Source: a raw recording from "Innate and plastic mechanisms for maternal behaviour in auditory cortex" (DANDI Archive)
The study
The authors image calcium in excitatory or inhibitory neurons of the auditory cortex of female mice while playing pure tones, pup distress calls, or calls morphed to be faster or slower. They ask how much of the cortex's sensitivity to pup calls is innate, and how experience with pups and oxytocin shape it.

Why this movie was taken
It belongs to a series following virgin females co-housed with a mother and litter and tested for pup retrieval every 12 h. This session was 24 h before NV25 first retrieved. Calls with changed intervals between syllables were played; the session name suggests versions of one call, p26 (unsure). Sound times are not stored, so no change can be tied to a sound. In vivo two-photon imaging, one grey panel: a calcium indicator (not named) in inhibitory neurons (listed strain C57BL/6), brighter as calcium rises with firing. The clip is an excerpt (raw frames 986-1219 of 2020), 232 frames over 59.14 s, about 0.26 s apart. A running mean of 3 frames (0.8 s) and slight smoothing blur fast changes; contrast is fixed, gamma 0.7. Motion and bleaching are uncorrected. Scale not recorded; orientation may be rotated or mirrored.

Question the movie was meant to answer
Do inhibitory neurons change brightness while morphed calls are played, and if so which cells, when, and how similarly?

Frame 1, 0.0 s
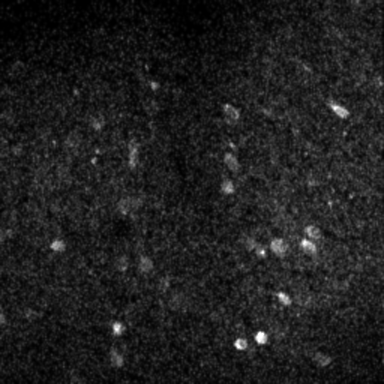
The field holds a sparse scatter of inhibitory neurons in the auditory cortex of a living female mouse, roughly two dozen visible cell bodies among unlabelled, mostly excitatory neighbours. Interneurons are a minority of cortical neurons, in other work about a fifth or less. They release GABA onto nearby cells and shape when and how strongly those cells answer sound. When an interneuron fires, calcium enters through voltage-gated channels and the indicator brightens, then fades over a second or so as calcium is cleared, so it sums spikes rather than resolving single syllables. The session probes whether these cells respond to pup calls with altered timing, a day before this virgin first retrieves a pup.

Several neurons, including one of the bright pair of round cells, show a ring with a dim centre, as expected when the indicator stays in the cytoplasm and out of the nucleus. The other cell of that pair is filled evenly, which could mean high calcium, heavy expression, indicator in the nucleus or a different optical section. An elongated cell tapers into what is probably a proximal dendrite, and small bright dots may be processes cut across. Most other cells are faint. One frame cannot separate firing from expression or depth, so this is only the baseline for judging later changes.

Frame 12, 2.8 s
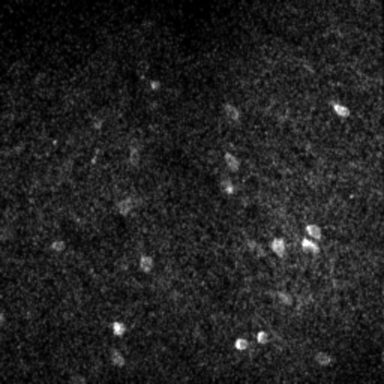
Brightness falls in some interneurons and rises in others, so the whole field is not simply fading, but tissue movement in depth could account for part of this. Three well-separated cells lose about half their brightness or more within 2.3 s: the oval cell above the bright round pair, the evenly filled cell of that pair, and a small isolated cell on the opposite side of the field. A shared time course like this fits calcium being pumped out after earlier firing. The evenly filled cell also gains a dim centre, which argues against permanent nuclear filling and leaves high initial calcium or a changed optical section.

In the last half second, the upper cell of the stacked pair nearly doubles in brightness and the haze between cells rises by about a fifth across much of the field, possibly the start of weak shared drive. However, some structures change as well: the elongated cell loses much of its probable dendrite, and the bright dot beside the cluster of the stacked pair and its rounded neighbour fades almost completely. Calcium alone would not readily reshape a cell, so the imaging plane has probably shifted slightly too.

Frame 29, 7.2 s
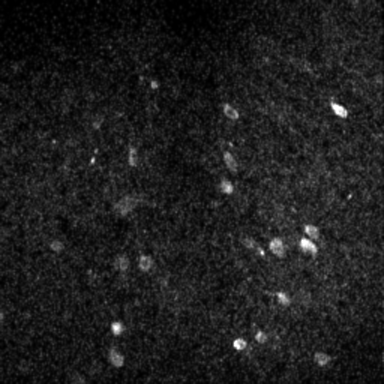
Weak shared activity is probably superimposed on slow movement of the cortex in depth. Between 3.1 and 3.8 s the stacked pair, the rounded cell and several cells on the opposite side are brighter than at 2.3 s, while the haze between cells stays about a fifth above its usual level. The elongated cell brightens over the same time and stays bright. Near 5.9 s the tissue around that cell and beyond it, toward the field's corner, brightens by about a third to a half and recovers within about a second. This local pulse, with the elongated cell at its brightest, suggests calcium in nearby labelled processes.

The oval cell above the round pair doubles to a peak at 6.7 s and is already falling by 7.2 s, which suits a brief transient in one cell. The dot beside the cluster returns at the same time, however, and both structures had faded together earlier, so a temporary return of the plane toward its starting depth remains possible. In the round pair, the cell nearer the oval cell dims by about 4.4 s and stays dim while its partner remains bright, from a change in its own firing or a tilted shift.

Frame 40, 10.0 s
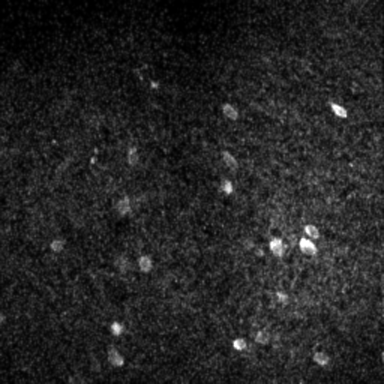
Interneurons across the whole field begin to brighten together in the last half second, the best candidate so far for shared activity. Between 9.5 and 10.0 s the rounded cell and the upper stacked cell rise by a fifth to a half, and so do the cell below the mid-field oval, the star-shaped cell, its ring-shaped neighbour and the lower-edge cells on that side. The haze between cells rises with them by about a third near the cluster and a quarter or more on the opposite side, which could be calcium in unresolved, labelled dendrites and axons. A common excitatory drive, sound-evoked or spontaneous, would produce this pattern. The haze adds some light to each cell body, but the cells gain several times more than the haze does.

Before this the section drifts: between 7.2 and 8.2 s the dot beside the cluster fades and the oval cell dims. The oval cell starts to recover by 9.2 s, ahead of the shared rise, and the dot partly returns by 10.0 s, so a depth shift may contribute locally. A depth shift alone would not readily brighten nearly all cells and the tissue between them. Whether the rise decays like a calcium transient will be the test.

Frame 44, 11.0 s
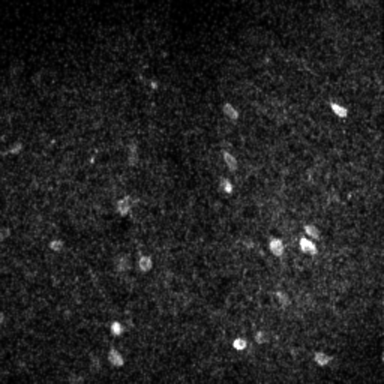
The shared drive peaks and then decays, as expected if a brief burst of input had raised calcium in interneurons throughout the field. Nearly every cell reaches its maximum between 10.2 and 10.8 s. Relative to 9.5 s, the ring-shaped cell beneath the star-shaped cell rises about 2.5-fold, both lower-edge cells on that side and the small isolated cell roughly double, and the rounded cell gains about 70%. The haze peaks at about 10.2-10.5 s, half to two-thirds above its usual level over much of the field, and has largely subsided by 11.0 s. The tissue holds its lateral position, and neither drift nor a change of section readily explains so general a rise and fall. Most cell bodies fade more slowly than the haze, as expected if calcium clears faster from thin processes. In striatal cholinergic interneurons, such neuropil signals report the cells' collective spiking [PMC6338468].

Recruitment is unequal: the elongated cell and the lower stacked cell rise only modestly from an already bright level. A faint cell with a process emerges near the edge from about 10.5 s, and the star-shaped cell gains short processes. These could be further responders or structures entering a slightly changed section.

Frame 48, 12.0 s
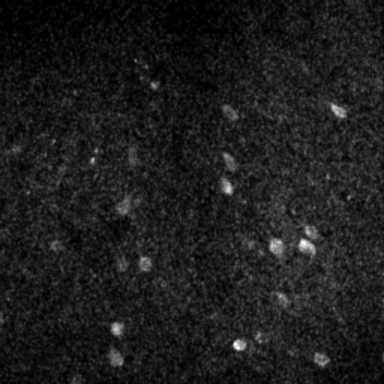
The interneurons are recovering from the shared burst, and clearance of calcium best explains why most of them dim together over this second. Cells that had risen at 10.2-10.8 s now fall in parallel: the upper lower-edge cell and the ring-shaped cell on the star-shaped cell's side, the brighter cell of the round pair, the rounded cell and the small isolated cell all lose a quarter to two-fifths of their brightness. The haze, already low at 11.0 s, falls only slightly further, so somatic calcium outlasts calcium in the fine processes. The lower stacked cell dims by about a third and shows a notch that may be its nucleus, so strong expression alone does not explain its earlier brightness.

The elongated cell also drops by almost two-fifths, ending well below its level before the burst. That extra loss could be a fall in its own firing or movement of its body out of the plane. Some drift is likely, since the star-shaped cell loses its short processes and the faint cell at the edge disappears, although both changes could also follow the fading signal. No second shared rise is evident.

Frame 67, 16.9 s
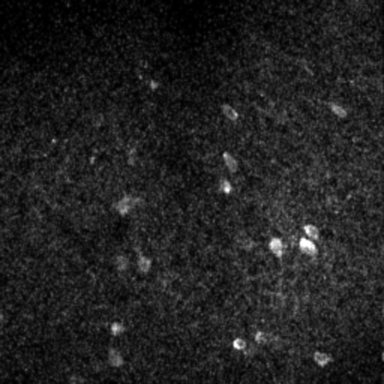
Interneurons outside the cluster quieten over most of this interval, then receive a weak pulse of shared drive at its end. From 12.0 to about 16 s the brighter cell of the round pair, both lower-edge cells on the star-shaped cell's side and the elongated cell each lose about half their brightness. This continues the fall after the 10 s burst but is too slow for clearance alone, so their firing is probably waning or the plane is drifting away from them. The oval cell fades early and stays faint.

Between 16.1 and 16.9 s the haze rises by about a quarter near the cluster and also across the opposite side. The stacked pair, rounded cell, star-shaped cell, cell below the mid-field oval and upper lower-edge cell brighten with it. The haze reaches less than a third of the rise seen at 10 s, and an almost equal haze at 14.3-14.6 s accompanied recovery of the lower stacked cell but hardly changed the rounded cell. Recurring weak drive, sound-evoked or spontaneous, is plausible. New strands and a short process on the rounded cell show that the section is changing too, so the case is weaker than at 10 s.

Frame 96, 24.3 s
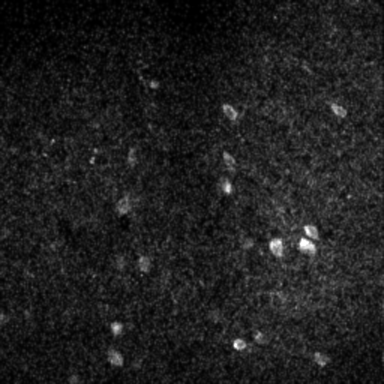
A group of interneurons outside the cluster raises its activity for several seconds, the main change of this interval. The brighter cell of the round pair climbs from 16.4 s to about twice its level, holds a plateau from 19.7 to 22.5 s, then declines. The upper lower-edge cell on the star-shaped cell's side nearly triples by 20.0 s and also falls after about 22.5 s. The cell below the mid-field oval is raised over the same period. The haze stays only slightly raised until about 20.2 s, then thins. Sustained firing in selected cells, rather than one brief burst, would produce this, although a slow shift in depth could favour those cells.

The cluster behaves differently. The rounded cell dims by 18.2 s and then swings up and down every second or two with little matching haze, so movement may cause part of its fluctuation, while the lower stacked cell remains comparatively bright.

Below the star-shaped cell, a thin process, probably a dendrite, becomes visible from about 17.7 to 19.5 s and is lost by 20.2 s. It was not visible at the 10 s burst, when the cells at both ends were bright, so a change of section is its likeliest cause.

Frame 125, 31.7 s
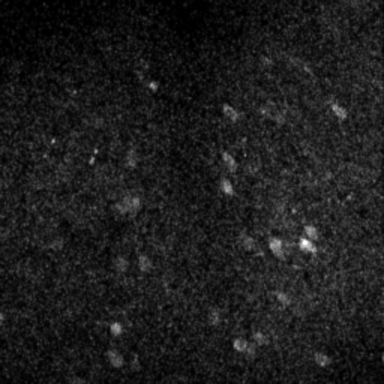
Most interneurons become dimmer overall while the cortex shifts in depth, so this is weak evidence of falling activity. The brighter cell of the round pair loses about half its brightness, completing the decline of its earlier plateau, and the rounded cell and upper stacked cell fall by two-fifths or more. The lower stacked cell stays bright until about 29.5 s.

A brief, weak shared rise interrupts the decline near 27 s. The upper lower-edge cell on the star-shaped cell's side nearly doubles between 25.3 and 27.4 s, and the ring-shaped cell, the star-shaped cell and the elongated cell brighten by a third to three-quarters. The haze rises by about a sixth on that side and less near the cluster. It fades within about a second, as a small calcium transient would.

The thin process beneath the star-shaped cell reappears at the same time, spanning most of the gap at 26.6-27.1 s. It remains partly visible to about 31 s, after the haze has gone, and is lost by 31.7 s. Calcium may have helped reveal it, but an oblique dendrite crossing the moving plane explains its longer visibility. Apparent contact does not show that the two cells are connected. The oval cell returns faintly from 29.2 s, which also favours a new section.

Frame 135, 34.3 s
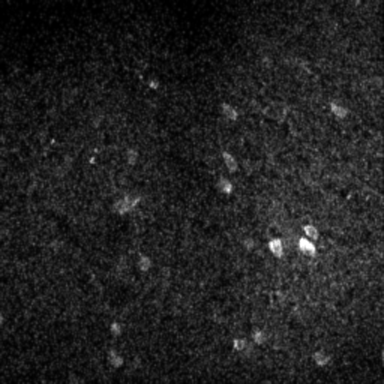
The cluster's interneurons probably receive another pulse of shared drive late in this interval. The rounded cell and the stacked pair brighten from about 33.5 s, most strongly between 33.8 and 34.3 s, and the surrounding haze rises with them. The drive is more local than the field-wide burst at 10 s: the haze on the star-shaped cell's side is only slightly raised, the elongated cell and the lower-edge cell beyond the round pair are just beginning to brighten, and the upper lower-edge cell on the star-shaped cell's side dims. Within the haze, a round dark gap above the rounded cell is probably an unlabelled cell body or a vessel outlined by labelled processes.

An earlier event is more selective. One cell of the round pair more than doubles between 32.0 and 32.5-32.8 s and is falling by 33.3 s, while its partner changes much less. The upper lower-edge cell rises by about half and falls again over the same time, and the haze hardly changes. This suits a brief calcium transient strongest in one interneuron, with weaker activity in at least one other.

The star-shaped cell shows an oblique process from 33.5 s and the upper stacked cell becomes a crisp ring, so a new section may add to the late brightening.

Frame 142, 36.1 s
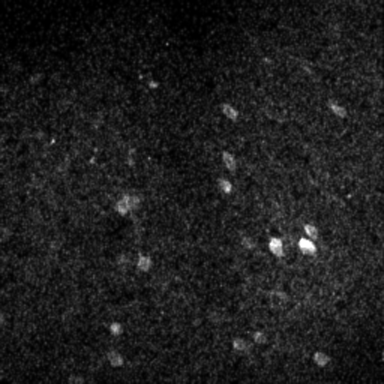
The shared drive peaks at about 34.6 s and then subsides in the interneurons' fine processes. The haze near the cluster reaches about 40% above its usual level, against only 10-15% on the opposite side, then loses half that rise within about 0.8 s and is back near baseline by 36.1 s. Several cells follow: the upper stacked cell peaks at 34.8 s and gives back more than half its rise, while the elongated cell and the lower-edge cell beyond the round pair brighten at 34.6-35.3 s and then dim. The rounded cell and the lower stacked cell stay bright throughout, from continued firing or slower somatic clearance. The round pair hardly responds, although both its cells brightened at 10 s, so the set of recruited interneurons differs between pulses.

The upper lower-edge cell on the star-shaped cell's side and the ring-shaped cell rise more slowly to 36.1 s, from their own firing or better alignment with the plane. A depth shift does overlap the decay: around 35.3-35.6 s the star-shaped cell loses its oblique process and the mid-field cell farthest from the cluster sharpens into a ring. Some of the haze loss may reflect that new section.

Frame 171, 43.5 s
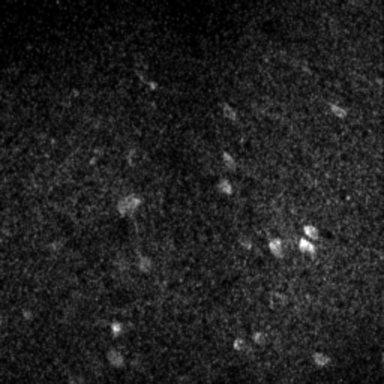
The interneurons in the cluster probably reduce their firing after the burst near 34 s, then partly recover in the last second. The rounded cell and the lower stacked cell decline unevenly to a low around 41.7-42.2 s, too slowly for clearance after one burst, so firing may be waning while the plane drifts. The lower cell's notch, probably its nucleus, opens from 38.7 s. The upper stacked cell instead rises around 39.7-40.7 s before dipping.

By 43.5 s all three brighten, the upper lower-edge cell on the star-shaped cell's side more than doubles from its level at 42.2 s, and one of the paired lower-edge cells rises by about two-thirds. The haze on the star-shaped cell's side rises by about a quarter, slightly ahead of that around the cluster. This could be new shared input reaching well beyond the cluster. The oblique dendrite below the star-shaped cell is visible at both 38.7 and 43.5 s, yet those lower-edge cells are much brighter at 43.5 s, which favours calcium over section alone. The match is imperfect: the paired dots above the star-shaped cell fade, and a faint cell appears near the field's edge.

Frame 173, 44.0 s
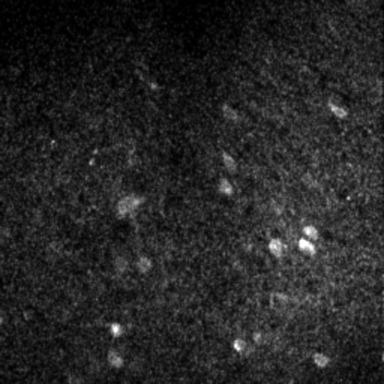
A strong pulse of shared drive is building in interneurons across the field. In half a second the brighter cell of the paired lower-edge cells almost doubles, and the upper lower-edge cell on the star-shaped cell's side, the lower-edge cell beyond the pair, the elongated cell and the lower cell beneath the upper lower-edge cell each gain a third or more. In the cluster, the rounded cell dips slightly at 43.8 s and then rises by about a quarter, while the stacked pair also brightens. The haze rises by about two-fifths around the cluster, with a smaller rise on the opposite side, where it was already raised at 43.5 s. Calcium in labelled dendrites and axons would explain it.

Recruitment is unequal. The dimmer of the paired cells and the star-shaped cell gain little, and the mid-field cell farthest from the cluster is barely changed so far.

The tissue also makes a small lateral step at 43.8 s, and the taper of the elongated cell lengthens, so movement accompanies the onset and may add to some changes. It would not readily brighten so many cells and the tissue between them together. A decay of the haze within a second or two would favour a calcium transient.

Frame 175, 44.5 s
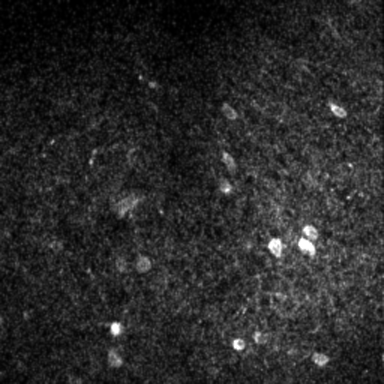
The shared drive reaches its peak in the interneurons' fine processes, with activity spread over most of the field. By 44.5 s the haze is about 80-90% above its usual level around and below the cluster and roughly 55% above it in the lower part of the star-shaped cell's side, the largest rise so far. The rounded cell and the lower stacked cell climb steadily through 44.3 s and gain about 25-40% over the half second. The upper lower-edge cell on the star-shaped cell's side, both paired lower-edge cells, the elongated cell and the lower-edge cell beyond the pair all gain more than a quarter as well. Such widespread recruitment suggests common input, or a change in the animal's state, though neither is recorded.

Participation still varies. The star-shaped cell is almost unchanged and the cell below the mid-field oval rises only slightly, although both responded clearly at 10 s. The elongated cell, the brighter paired cell and the mid-field cell farthest from the cluster also sharpen into rings, and the dots above the star-shaped cell join into a short process. A slightly different section may sharpen these outlines without explaining the general rise.

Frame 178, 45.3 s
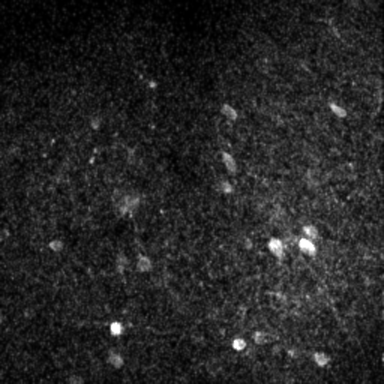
The shared drive has peaked, and calcium starts to leave the fine processes while several interneuron cell bodies are still filling. The haze stays high at 44.8 s and has lost a little over a third of its rise by 45.3 s, a slower decay than after the 10 s burst, so input probably lasted longer or recurred. The upper stacked cell falls by about a fifth, and the cell below the mid-field oval falls too. In contrast, the upper lower-edge cell on the star-shaped cell's side and the brighter paired cell rise to near their maxima, and the rounded and lower stacked cells remain bright. Continued firing or slow somatic calcium handling would produce this lag.

On the star-shaped cell's side, the small isolated cell brightens by half between 44.5 and 45.3 s. It also doubled during the 10 s burst, so its reappearance is probably a late calcium response as much as a new section. A second faint cell appears from 44.8 s that showed no such response at 10 s, and it may be entering the plane. The process beneath the star-shaped cell is traceable again, and the elongated cell loses its dim centre, so the section is changing as well.

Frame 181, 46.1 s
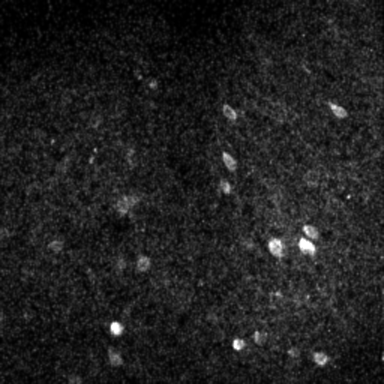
The interneurons' fine processes finish losing most of their calcium, while cell bodies clear at different rates. The haze around and below the cluster falls to near its usual level by 46.1 s, so the whole decline takes about one and a half seconds from its peak, a plausible course for a calcium transient. The upper stacked cell continues to dim slightly, the rounded cell and the brighter paired cell start to decline, and the small isolated cell on the star-shaped cell's side loses more than a quarter of its brightness after a peak at about 45.3-45.6 s. The upper lower-edge cell and the lower stacked cell remain close to maximum, so they are probably still firing or clearing calcium slowly.

The mid-field oval responds late: it reaches its own peak at about 45.6-46.1 s, roughly a second after the haze, at well over half above its level before the pulse. Delayed firing would explain this, but better alignment with the plane could contribute. The rounded cell and the mid-field cell farthest from the cluster regain dim centres, probably nuclei, and the process beneath the star-shaped cell weakens, so some movement continues. No new shared rise is evident.

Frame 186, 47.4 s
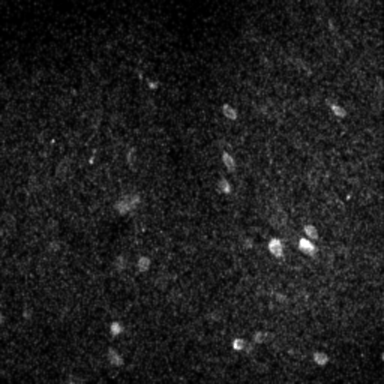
The interneurons show no new shared burst; most cells recruited near 44.5 s are now returning toward their earlier levels. The upper lower-edge cell on the star-shaped cell's side, which had stayed near maximum since about 45 s, loses half its brightness in 1.3 s. Its decay comes more than a second after that of the haze, so its firing probably lasted longer than the shared input. The brighter paired cell, the lower-edge cell beyond it, the upper stacked cell, the elongated cell and the mid-field oval decline too, by roughly a fifth to a third, and the small isolated cell becomes faint again. The rounded cell and the lower stacked cell fall only slightly and remain bright. This spread of decay times suggests that interneurons differ in how long they fire or how quickly they clear calcium after a common input.

The ring-shaped cell and the mid-field cell farthest from the cluster instead reach small peaks around 46.6 s, either late activity or a favourable section. Some depth movement continues, since the star-shaped cell broadens and the elongated cell loses part of its taper. Faint strands below the cluster weaken without any new pulse of haze.

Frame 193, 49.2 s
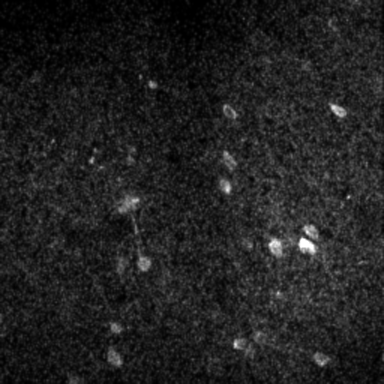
A weak, partial pulse of shared drive probably begins near 48.4 s, alongside a shift in depth. The haze rises by about a quarter around the cluster and by a tenth or more across most of the field by 49.2 s. The star-shaped cell gains about two-thirds, the elongated cell and the ring-shaped cell about half, and the stacked pair rises modestly, while the rounded cell brightens only slightly. Others do not join: the brighter paired cell, the lower-edge cell beyond it and the upper lower-edge cell on the star-shaped cell's side keep dimming, although all three were strongly recruited near 44.5 s. The drive is therefore selective as well as weak.

The thin process beneath the star-shaped cell, faint at 48.1 s, doubles in contrast by 48.9-49.2 s and spans nearly the whole gap to the ring-shaped cell. It joins a tapered corner of that cell, so it is probably its dendrite; this does not show a synapse. Neurons do not extend dendrites this far in a second, so the process must have entered the plane or brightened with calcium. Its likely parent brightens with it, but the process stayed unseen at 10 s when that cell was brighter still, which favours movement.

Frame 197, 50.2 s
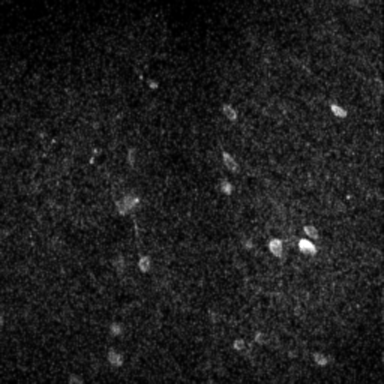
The weak shared pulse subsides, and the interneurons that joined it dim while the plane keeps moving. The haze around the cluster returns to its usual level by 50.2 s, and the star-shaped cell, upper stacked cell and rounded cell lose about a fifth to a third of their brightness. The elongated cell peaks slightly later, at 49.7 s, before declining. This fall over about a second suits calcium clearance after modest drive. The lower stacked cell stays bright throughout, so sustained firing or strong expression remains possible there, and the brighter paired cell keeps dimming toward the level it had before the 44.5 s pulse.

Depth movement is also evident. The cell beneath the star-shaped cell changes toward a crisp ring by 50.2 s and the oval cell below the cluster fades, probably because nuclei and proximal dendrites are being cut at a new level. The thin process between that ring-shaped cell and the star-shaped cell remains nearly as clear as at 49.2 s, even as the haze and both cell bodies fade. This separates its visibility from calcium in those cells and supports a favourable section.

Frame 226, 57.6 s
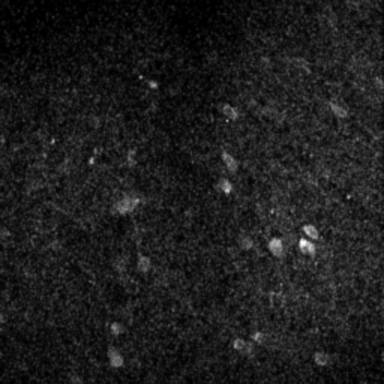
The elongated cell shows the clearest sustained decline of this interval, but the drifting cortex probably accounts for part of it. The cell stays fairly bright through 51.5 s, dims unevenly to 55.0 s, and is faint by 56.1 s. That is too slow for calcium clearance after one burst, so either its firing is waning or its body is leaving the plane. Its taper is still traceable at 57.6 s although the body is dim, which suits a section through the cell's edge.

Two other cells act more briefly. The brighter paired lower-edge cell rises by about three-quarters to a peak near 52.5 s and then declines over several seconds, while the upper lower-edge cell on the star-shaped cell's side nearly doubles at 52.0-52.5 s and has largely fallen by 53.0 s. Both were also strongly recruited near 44.5 s, but this time the haze hardly changes, so their activity is not part of a field-wide pulse.

The dendrite below the star-shaped cell fades by about 51.2 s and afterwards shows only faintly and intermittently, for example at 52.2 and 55.3 s, as expected from movement. The lower stacked cell dims by 51.5 s and keeps a notch, so its earlier brightness cannot rest on strong expression alone. No shared burst occurs in this interval.

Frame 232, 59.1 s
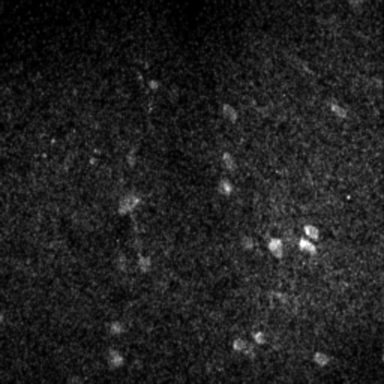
Many interneurons end the clip brighter, probably through a modest further shared drive combined with a new section. Haze rises from about 58.1 s, by about a quarter near the cluster and a tenth on the opposite side, and persists to the end. The stacked pair and the rounded cell gain a fifth to a half, and one of the paired lower-edge cells almost doubles, mainly between 57.6 and 58.6 s, more than its partner. The oval cell above that pair and the lower-edge cell beyond it also rise by about two-thirds, so the drive is not confined to the cluster, although the star-shaped cell and the small isolated cell change little.

The plane is moving over the same time. The upper stacked cell and the mid-field cell farthest from the cluster lose their ring outlines around 58.4-58.6 s, and the lower stacked cell narrows into an oblique band. The dendrite below the star-shaped cell becomes partly visible again by 59.1 s, mainly nearer that cell. The elongated cell's body recovers slightly, by about a quarter, well short of its earlier brightness.

The clip ends before any decay can test this rise, and without sound times none of these rises can be called a response to calls.

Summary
Inhibitory neurons in the auditory cortex release GABA onto nearby cells, limiting when and how strongly those cells answer sound. Firing admits calcium, so the indicator brightens and then fades as calcium is cleared.

Over 59 s, interneurons across the field brightened together in two strong pulses, peaking near 10.2-10.8 and 44.5 s. A third near 34.6 s was stronger on the cluster's side. The haze between cells, probably calcium in labelled dendrites and axons, rose by about 66%, 80-90% and 40% near the cluster. It lost half of each rise in roughly 0.5-0.8 s after the first and third pulses and 1.3 s after the second, as expected for calcium transients. Weaker shared rises came near 3, 17, 27, 49 and 58-59 s; the decay of the last was not filmed. Some cells also acted apart from the haze: one paired lower-edge cell more than doubled near 32.5 s, its partner and the upper lower-edge cell were raised from about 17 to 23 s, and both of those peaked again near 52.5 s.

The cortex also drifted slowly in depth. Rings, tapers and a dendrite came and went, so many smaller changes remain ambiguous.

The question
Partly. Interneurons do change brightness, but this movie cannot show that morphed calls cause it, because sound times are missing and depth drift is uncorrected. At 10 s nearly all measured cells rise together within about half a second; at 44.5 s most do, with peaks spread over one to two seconds; at 34.6 s about half do. Size differs by cell and by pulse. Net of the haze, the brighter paired cell and the upper lower-edge cell rise more than fourfold at 44.5 s but not at all in the 34.6 s pulse, while the ring-shaped cell rises most at 10 s. Activity is therefore both shared and individual. Such a field-wide rise and fall is hard to explain by depth movement alone, and similar brief rises occur in two other recordings of this same field and in one from another mouse. In other cortex, inhibitory activity also depends strongly on arousal and running [PMC9279161], so spontaneous or movement-related drive is as possible as sound.

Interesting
1. Cell bodies outlast the haze. After 44.5 s the haze is nearly gone by 46.1 s, while the upper lower-edge cell holds near its maximum until then and the mid-field oval peaks about a second late. In striatal cholinergic interneurons, neuropil signals reflect collective spiking [PMC6338468]; here the lag could mean longer firing or slower clearance in some somata. Confidence is moderate to low. Faster imaging with a calcium-insensitive marker, aligned to sounds, would test it.

2. Slow trends diverge: the rounded cell and lower stacked cell are brighter at 36.1 and 46.1 s than at 0.0 s, while the oval cell and the initially brightest paired cell are much dimmer. Uniform bleaching cannot explain this. It could reflect different subtypes or brain states, or simply tilted drift. Confidence is low. Rapid volumetric imaging, pupil tracking and later subtype staining would separate these.

3. A thin process joins the lower cell beneath the star-shaped cell, clearest near 18-19, 27 and 49-50 s. It is probably that cell's dendrite. It stayed unseen at 10 s, when the cell was brightest, so depth rather than calcium mainly controls its visibility. Whether the cells connect is a guess; in other work, some interneurons are linked by synapses or gap junctions. A z-stack and paired recordings would tell.

